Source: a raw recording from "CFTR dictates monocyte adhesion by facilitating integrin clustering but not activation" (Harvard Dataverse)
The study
The authors ask how the chloride channel CFTR, mutated in cystic fibrosis, affects monocyte adhesion through integrins. Flow-chamber recordings were made on three days, with or without the chemokine CCL2 and with 0, 10 or 50 µM CFTR inhibitor.

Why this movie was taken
It is one field of many, collected to compare monocytes under flow across these conditions. Here: CCL2 plus 50 µM inhibitor (compound and timing not recorded), 8 September 2022. Cell source is not recorded for this assay; other folders use human blood monocytes. The paper describes a chamber coated with P-selectin and ICAM-1. Single panel, transmitted light with DIC-like relief; nothing is labelled, so integrins cannot be seen. Dark bands at top and bottom appear to be channel walls. Flow is inferred to run right to left; shear stress is unknown. 512 x 512 px, about 0.97 µm per pixel (inferred). 30 raw frames, 0.1 s apart (inferred), 0 to 2.9 s, without registration or shading correction. No addition during the movie is recorded; time since flow began is unknown. Cell density differs between fields. 'Adherence' names the assay, not each cell's behaviour.

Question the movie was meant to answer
Under flow, with CCL2 and CFTR inhibitor, which cells stay in place and which move, and how?

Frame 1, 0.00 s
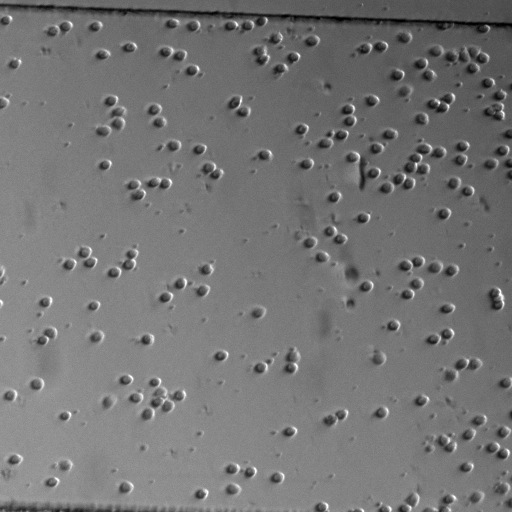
Monocytes lie on a surface that mimics inflamed vessel wall. In such chambers, P-selectin binds PSGL-1 on the monocyte, and these fast-breaking bonds let the cell roll under shear. CCL2, acting through its receptor CCR2, normally signals integrins such as LFA-1 and Mac-1 to extend and grip ICAM-1, turning rolling into arrest. The experiment asks how this step fares when CFTR is inhibited. The inhibitor could act through chloride flux, membrane potential or signalling near the integrins, but none of these is visible here.

Well over a hundred cells are at or near the substrate, so many have already been captured or have settled. Most are compact and round, roughly 10 µm across, with no obvious broad spreading, which fits rolling, recent arrest or simple resting equally well. They are denser toward the presumed upstream side, and many sit in pairs or small clusters, perhaps because bound cells catch passing ones through PSGL-1 and L-selectin, though chance contact or clumping beforehand could do the same. A few softer-edged cells probably lie above the focal plane or are moving. The much smaller bodies may be platelets or debris. One faint streak, over 200 µm long and near the lower wall, is probably a cell carried freely by the stream and smeared during the exposure. One frame cannot separate held from rolling cells; displacement over the next seconds must.

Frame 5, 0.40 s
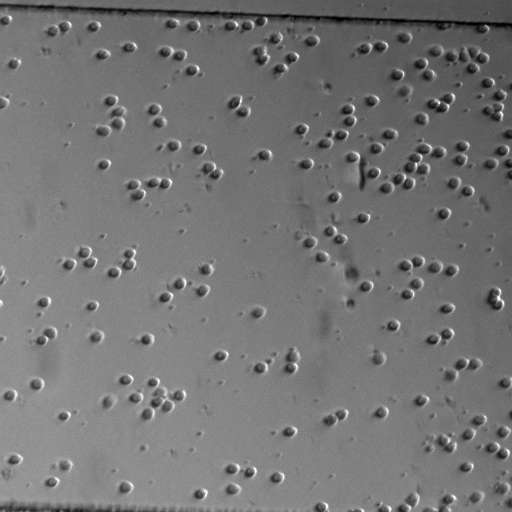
Most monocytes hold position against the flow, while a minority creep downstream, which fits slow rolling on P-selectin. Scattered movers, such as the upper cell of a pair near the middle of the downstream half, advance about 1-2 µm in 0.4 s, roughly 3-5 µm/s, while close neighbours stay put, so drift of the field cannot explain it. The middle cell of an upstream trio shifts about 3 µm, mostly downstream, as its partners stay, bending the stack. It could be rolling past them or pivoting on a contact.

The stream itself shows how strongly the creepers are braked. The faint streak near the lower wall runs on to the downstream edge in the first 0.1 s, so an unattached cell is carried at about 2 mm/s, several hundred times faster. PSGL-1 bonds breaking behind and re-forming ahead would probably provide that brake. The still cells may be held by integrin-ICAM-1 bonds, but 0.4 s cannot exclude a pause between rolling steps, and inhibitor effects need the comparison fields. The softer-edged cells also stayed put, so motion does not explain their blur, as I suggested earlier.

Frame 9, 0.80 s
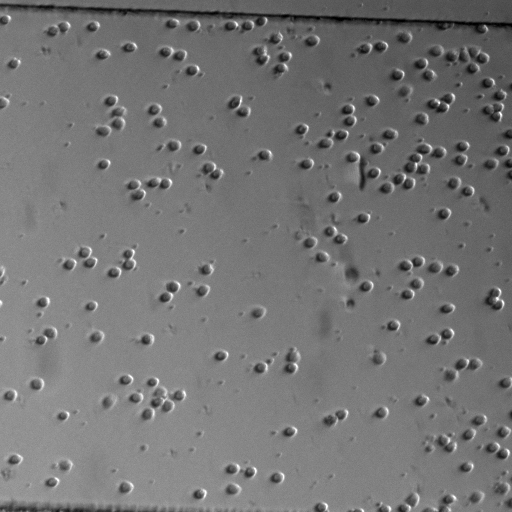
The movers now separate by pace, with most monocytes still held against the flow. A scattered minority keeps creeping downstream, including the upper cell of the pair noted earlier, which advances about 1 µm (2-3 µm/s). Two cells travel about 6-7 µm (roughly 16 µm/s) and end up beside stationary neighbours. One is at the edge of a small group near the upper wall; the other is near mid-channel in the downstream half. The spread fits rolling, in which speed probably depends on how many P-selectin-PSGL-1 bonds each cell has at its trailing edge.

The mid-channel cell also slips sideways toward its partner, across the flow direction. It may be drawn in by a tether or cell-cell contact, or steered by disturbed flow around the held cell; neither can be seen here. Whether it stops there will show if such contacts help capture.

I see no clear detachment. The stationary cells have now held for 0.8 s, which favours firm adhesion but does not show which integrin holds them.

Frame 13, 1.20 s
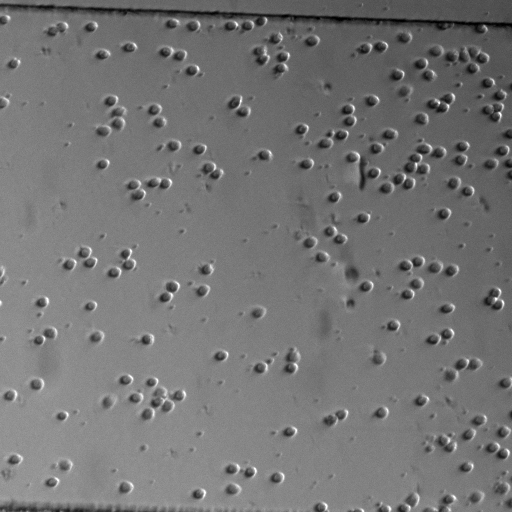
The two quickest monocytes have braked, one almost to a halt, which fits stop-and-go rolling. The mid-channel cell advances less than 1 µm (about 2 µm/s) and now rests against the upstream side of its stationary partner. The cell in the group near the upper wall covers about 2 µm. P-selectin-PSGL-1 bonds probably hold each cell until a trailing bond breaks, letting it lurch until the next bond loads. The mid-channel cell braked as it reached a held neighbour, so contact may help slow a roller, but 0.4 s of near-stillness is not arrest.

The upper cell of the other downstream pair does the reverse, advancing about 2.5 µm, half of it in one short jump near 1.0 s, and drawing level with its held partner. Elsewhere in the downstream half, scattered cells creep 1-2 µm, including a small one sliding ahead of its motionless partner. Several creepers look small and compact, perhaps because they have flattened less and have fewer bonds, though size alone could explain it.

A faint streak entering from upstream at 1.2 s is probably another freely carried cell. Below it, most monocytes have now held for 1.2 s. They show no obvious spreading, so they are held without visible post-arrest shape change.

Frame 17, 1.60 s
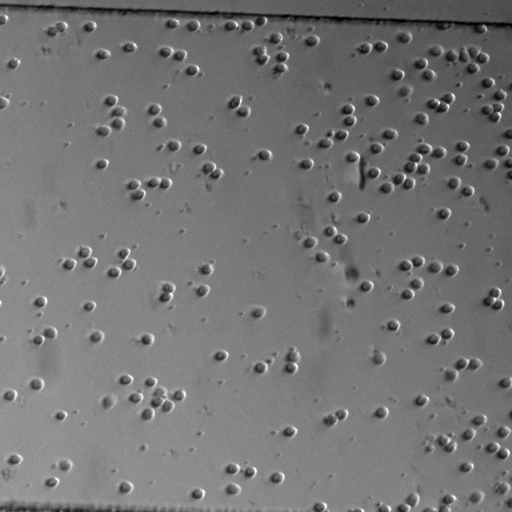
The mid-channel monocyte that had dashed up to its partner and then stalled now gives way again, showing that short stillness is not proof of arrest. It moves only about 1 µm between 0.8 and 1.4 s, then lurches 4-5 µm downstream by 1.6 s while the partner holds. The two centres draw closer, from about 12 to 9 µm, and the mover's outline softens, so it probably tilts or rides partly over its neighbour as it pivots. Perhaps a trailing P-selectin-PSGL-1 bond broke while a remaining bond, or contact with the partner, kept the cell from being swept away. In neutrophils rolling on P-selectin, each tether that breaks gives a similar forward microjump [PMC4928115]. The cell is not especially small, which weakens my suggestion that movers tend to be compact.

Elsewhere in the downstream half, scattered cells creep roughly 1-2 µm (about 2-5 µm/s), including the upper cell of the other pair; the small cell ahead of its motionless partner and the mover near the upper wall gain less than 1 µm. The streak of the freely carried cell reaches the downstream edge at 1.3 s, uncaptured within view.

Most monocytes, particularly upstream, have now held for 1.6 s, so stable adhesion persists with inhibitor present, although the inhibitor's effect cannot be judged from this field alone.

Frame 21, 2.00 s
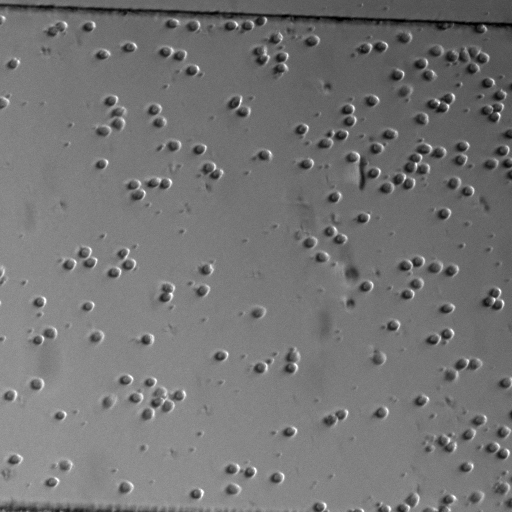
Rolling continues in a minority of monocytes, and slow creep again dominates, but a long-still cell starts to move. At the upstream edge, a monocyte that had shifted by no more than about 0.5 µm in 1.6 s gives way near 1.7 s and advances about 1.5 µm toward a held neighbour. At the downstream edge near the upper wall, another moves about 3 µm, most of it after 1.8 s, and is leaving the field. A lone monocyte in the downstream half creeps about 1.5 µm in 0.4 s (roughly 4 µm/s), spread over several small steps; a few others gain about 1 µm. Since the lone cell touches no neighbour, contact is not needed for braking; P-selectin-PSGL-1 bonds breaking and re-forming probably suffice.

The monocyte that lurched against its mid-channel partner now shifts by less than 1 µm and stays beside it. It has been caught again, perhaps by fresh substrate bonds or by the partner, but such a short pause does not show integrin arrest. The small cell ahead of its motionless partner also barely advances.

Two faint streaks cross between 1.7 and 1.9 s, probably freely carried cells moving at about 2-2.5 mm/s, and neither stops in view. Beneath that flow most monocytes have held for 2 s without visible spreading. That strengthens the case for firm adhesion, without identifying the bonds responsible.

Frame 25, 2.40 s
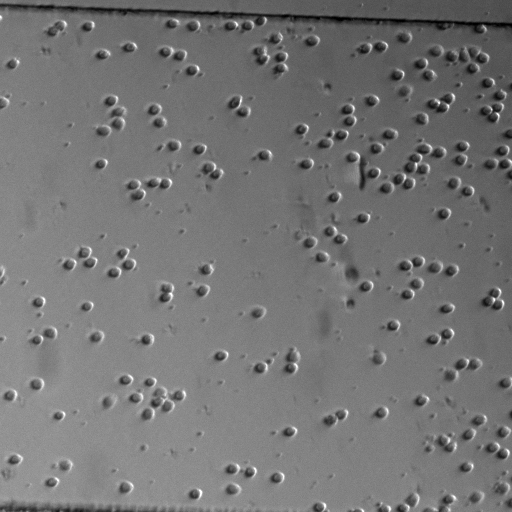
Slow rolling continues in a minority of monocytes, and it is plain upstream too. Near the upstream edge, the cell that recently began to move closes a further 2-3 µm on its motionless neighbour, mostly late in the interval. In a nearby trio, two members edge forward about 1 µm each while the third shifts only about half as far, so bonds seem to give way cell by cell, even within a cluster.

In the downstream half, the upper cell of the mid-channel pair gains about 1 µm over its held partner, and several cells, including ones near each wall, creep about 1-1.5 µm (roughly 3 µm/s). Their persistent, small advances fit P-selectin-PSGL-1 bonds breaking and re-forming under load, though integrins could share the work: in neutrophils, β2 integrins support slow rolling as well as firm adhesion [PMC9692129].

Most monocytes have now held for 2.4 s, with no clear detachment or spreading. Rolling and stable adhesion thus coexist under this CCL2-plus-inhibitor condition; what sets their balance remains unseen.

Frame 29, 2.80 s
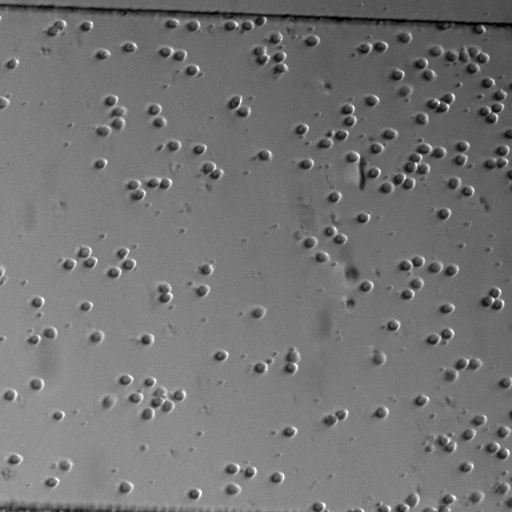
Slow rolling continues, and several monocytes that had been creeping or paused now step further than their held neighbours. The upper cell of the mid-channel pair moves about 2.5 µm (roughly 6-7 µm/s) and has drawn slightly downstream of its partner. The small cell ahead of its motionless partner resumes at a similar pace after nearly stopping, so its pause was not arrest. Bonds that load and break intermittently, probably P-selectin-PSGL-1, would give this rhythm.

Near the upstream edge, the cell approaching its neighbour gains another 2-3 µm and now appears to touch it. In the nearby trio, a second member shifts about 2 µm while one partner stays put, so the cluster is rearranging rather than sliding as a unit. Contact evidently does not lock cells in place.

Most monocytes have now held for 2.8 s, without visible spreading or clear detachment. Firm integrin adhesion remains the likely explanation, but how CFTR inhibition alters the held fraction needs the comparison fields.

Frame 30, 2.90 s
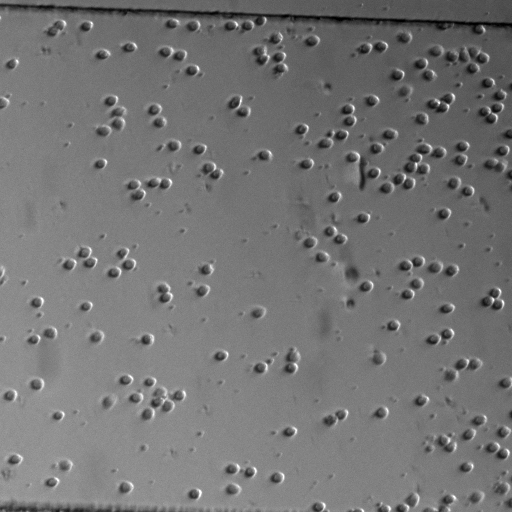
A monocyte in a pair at the upstream edge, the one that had just come up against its held neighbour, gives way abruptly. In 0.1 s its centre shifts about 3 µm, mostly across the flow, while the partner holds. A faint ghost remains where it was, so its softened outline probably comes from moving during the exposure, though it may also tilt or partly lift. A substrate bond probably broke, letting the cell pivot around its partner. A second cell passing above the focal plane could also distort its outline, and one frame cannot decide. If it did pivot, touching a held cell deflects a roller without arresting it. A dark edge at the upstream limit of the field, already faint at 2.8 s, is probably another cell creeping in.

Elsewhere, the upper cell of the mid-channel pair gains another 1 µm past its partner; other movement is smaller and too slight to separate creeping from holding. Over 2.9 s most monocytes kept their place and a minority rolled intermittently. Under CCL2 plus inhibitor, then, sustained adhesion and slow rolling coexist, but the role of CFTR or particular integrins cannot be read from this field alone.

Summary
In this chamber, rolling monocytes are probably braked by fast-breaking P-selectin-PSGL-1 bonds, and CCL2 should activate integrins that grip ICAM-1 and stop them. The movie shows only the mechanical outcome. Most monocytes held position from 0 to 2.9 s without visible spreading, while at least four faint streaks, probably freely carried cells, crossed the field at about 2-2.5 mm/s. About eighteen of some 180 cells moved more than 3 µm. Most travelled only 4-9 µm in total, and some, including a lone downstream cell, crept almost evenly at about 3 µm/s, so my stop-and-go description does not fit every roller.

Two quicker cells advanced about 6-7 µm between 0.4 and 0.8 s, then slowed beside held neighbours. The mid-channel one nearly stopped against its partner until 1.4 s, lurched 4-5 µm by 1.6 s, paused again, and worked past the partner by 2.9 s. Upstream, a cell still until about 1.7 s came up against a held neighbour by about 2.8 s and shifted abruptly at 2.9 s. I saw no clear detachment; rollers at the downstream edge simply left the field.

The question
The movie partly answers it. Most monocytes stay in place under flow, as comparing 0 and 2.9 s shows. A minority moves downstream by slow creep, brief lurches (0.6-0.8 and 1.4-1.6 s) or turning around a held neighbour (0.8-2.9 s). Their speeds, several hundred times below the stream's, fit bond-braked rolling, possibly with integrin help, although sliding cannot be excluded because cell rotation is unresolved.

Holding for 2.9 s favours firm adhesion but does not prove integrin arrest, since some cells paused and then moved. Comparison fields from the same day support a CCL2 effect: about half the cells moved more than 3 µm in three fields without CCL2, with or without inhibitor, against about 10% here and 2% in a second field of this condition. CCL2 alone also gave about 2% in one field. So most cells hold under CCL2 despite 50 µM inhibitor, but the two inhibitor fields differ too much to show what it changes. Shear, prior flow time and cell density are not controlled.

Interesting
1. Rollers turn around held monocytes. The mid-channel cell keeps about one cell diameter (9 µm) from its partner from 1.6 to 2.9 s, and an upstream trio's middle cell swings downstream. Cell-cell adhesion, possibly L-selectin-PSGL-1, or simple obstruction could explain this. I am confident of the motion, not the cause. Test: block L-selectin and track neighbouring pairs.

2. Rollers make up a larger share of cells in the downstream half here (about 12 of 71, against 6 of 108 upstream). Upstream cells may have arrived earlier and matured their bonds, or coating and shear may vary. The CCL2-alone field shows no such gradient, so it may be local to this field. Test: reverse the flow, map the coating and record several positions from flow onset.

3. Several larger, softer-edged monocytes never move. They may be flatter and more strongly attached, or be a different subset or damaged cells; focus could also soften them. I am sure they hold, but unsure why. Test: image contact area by interference reflection, add CD14/CD16 and viability stains, then raise shear stepwise.

